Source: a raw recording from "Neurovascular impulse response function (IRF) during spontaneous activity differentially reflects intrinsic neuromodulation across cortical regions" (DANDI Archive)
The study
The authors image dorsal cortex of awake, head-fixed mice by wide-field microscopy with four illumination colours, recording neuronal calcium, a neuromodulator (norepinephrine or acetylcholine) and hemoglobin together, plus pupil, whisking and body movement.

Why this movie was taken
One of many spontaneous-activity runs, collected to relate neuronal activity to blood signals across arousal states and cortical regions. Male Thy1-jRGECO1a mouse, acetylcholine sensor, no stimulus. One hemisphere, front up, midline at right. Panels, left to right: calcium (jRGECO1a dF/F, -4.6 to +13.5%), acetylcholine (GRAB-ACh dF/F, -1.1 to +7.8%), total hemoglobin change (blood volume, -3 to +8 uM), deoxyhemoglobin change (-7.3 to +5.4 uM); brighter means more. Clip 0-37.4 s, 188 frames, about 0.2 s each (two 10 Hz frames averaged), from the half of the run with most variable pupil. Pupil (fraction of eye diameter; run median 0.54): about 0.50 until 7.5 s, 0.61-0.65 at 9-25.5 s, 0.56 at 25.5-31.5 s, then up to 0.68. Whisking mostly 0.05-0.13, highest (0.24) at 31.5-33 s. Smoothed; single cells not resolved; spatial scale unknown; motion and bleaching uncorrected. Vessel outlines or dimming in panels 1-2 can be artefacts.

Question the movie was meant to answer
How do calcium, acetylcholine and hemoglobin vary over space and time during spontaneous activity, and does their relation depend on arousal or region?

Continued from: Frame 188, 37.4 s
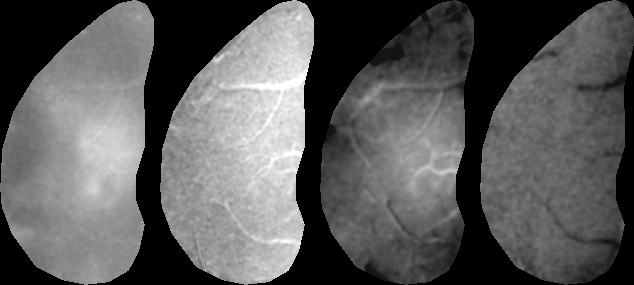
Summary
Cortical neurons, cholinergic input and vessels form a coupled system, but each works on its own spatial scale. Calcium moves between areas within fractions of a second, blood signals follow broad waves by about half a second to a second, and acetylcholine changes mostly across the whole hemisphere. With the pupil fairly small, broad calcium waves came at about 1.2, 4.4–4.8 and 7.0 s, separated by quiet (3.0 s). The last of these became a raised state as the pupil widened: firing stayed high until 10.4 s with a peak at 8.8 s, acetylcholine climbed from 6.8 to 8.8 s, a medial, probably arterial tree filled, and deoxyhemoglobin fell. Firing and hyperemia then ended despite the wide pupil. Blood volume was lowest at 12.0–12.2 s and deoxyhemoglobin highest at 12.6–12.8 s. From 13 to 30 s lateral activity alternated with weaker or stronger central-medial waves, with brief hyperemias at 18.4–18.8 and 27.4 s. The strongest calcium surge came at 31.4–31.6 s, around peak whisking, and firing stayed high until about 34.4 s. Hyperemia peaked at 33.6 s, and acetylcholine stayed raised to the end. Another medial wave was highest at 36.4–36.8 s.

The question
This movie answers it partly. Over the first 30 s, with slow drift removed, central-medial blood volume follows local calcium by about 0.6 s (correlation 0.7), and deoxyhemoglobin tends to fall in the same window. At the lateral edge and in frontal cortex the blood-volume link is no stronger than chance (about 0.15), so coupling looks regional, although frontal vessels are also the most affected by movement. Anterolateral branches did fill after the strong anterolateral firing of 32.2 s. Acetylcholine rises with broad waves, with no measurable lag (correlation with mean calcium 0.90), and little with lateral foci. Four other recordings, one from this mouse, show the same (0.81–0.91). It also mirrors deoxyhemoglobin here (−0.87), but in one other mouse that mirror is much weaker (−0.43) while the calcium link persists, so blood alone is unlikely to explain it. With these two sensors on a four-colour microscope, calcium-indicator light contributes about 3–9% of the acetylcholine channel (PMC11177117), too little for the rise seen here, about 0.35% per 1% of calcium. The largest joint rises accompany pupil dilation or whisking (7–10 s, 31–34 s), yet acetylcholine fell to baseline while the pupil stayed wide (12.6 s), so it follows the change in arousal better than pupil size. Whether arousal changes the coupling itself remains unsettled: episodes are few and movement is uncorrected.

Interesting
1. Lateral and central-medial networks take turns, and a compact lateral area falls silent while its neighbours fire (19.4, 21.0, 28.8 s). The two are not simply opposed: at 12–30 s lateral calcium tends to follow central-medial calcium by about 0.4 s. This could mean a spreading sequence, inhibition followed by rebound, or thalamic gating. Confidence in the pattern is moderate, in the cause low. Test: register an area atlas, image inhibitory neurons, and silence one network or its thalamic input.

2. Acetylcholine is nearly uniform although calcium is regional: during the high-arousal phase frontal cortex carried as much as central-medial cortex with about half the calcium (35.2 s). Release may be a broadcast timed to cortex-wide waves rather than to local firing. Confidence is low to moderate because of blood contamination. Test: an acetylcholine-insensitive sensor, plus calcium imaging of basal forebrain axons.

3. Hyperemia is followed by low blood volume and rising deoxyhemoglobin while the pupil stays wide (11.4–12.8 s). Reduced firing, vascular undershoot or norepinephrine-driven constriction could explain this. Confidence in the sequence is high for this episode, in the mechanism low. Test: align many dilation onsets, image norepinephrine and arteriole diameter, and block adrenergic receptors locally.

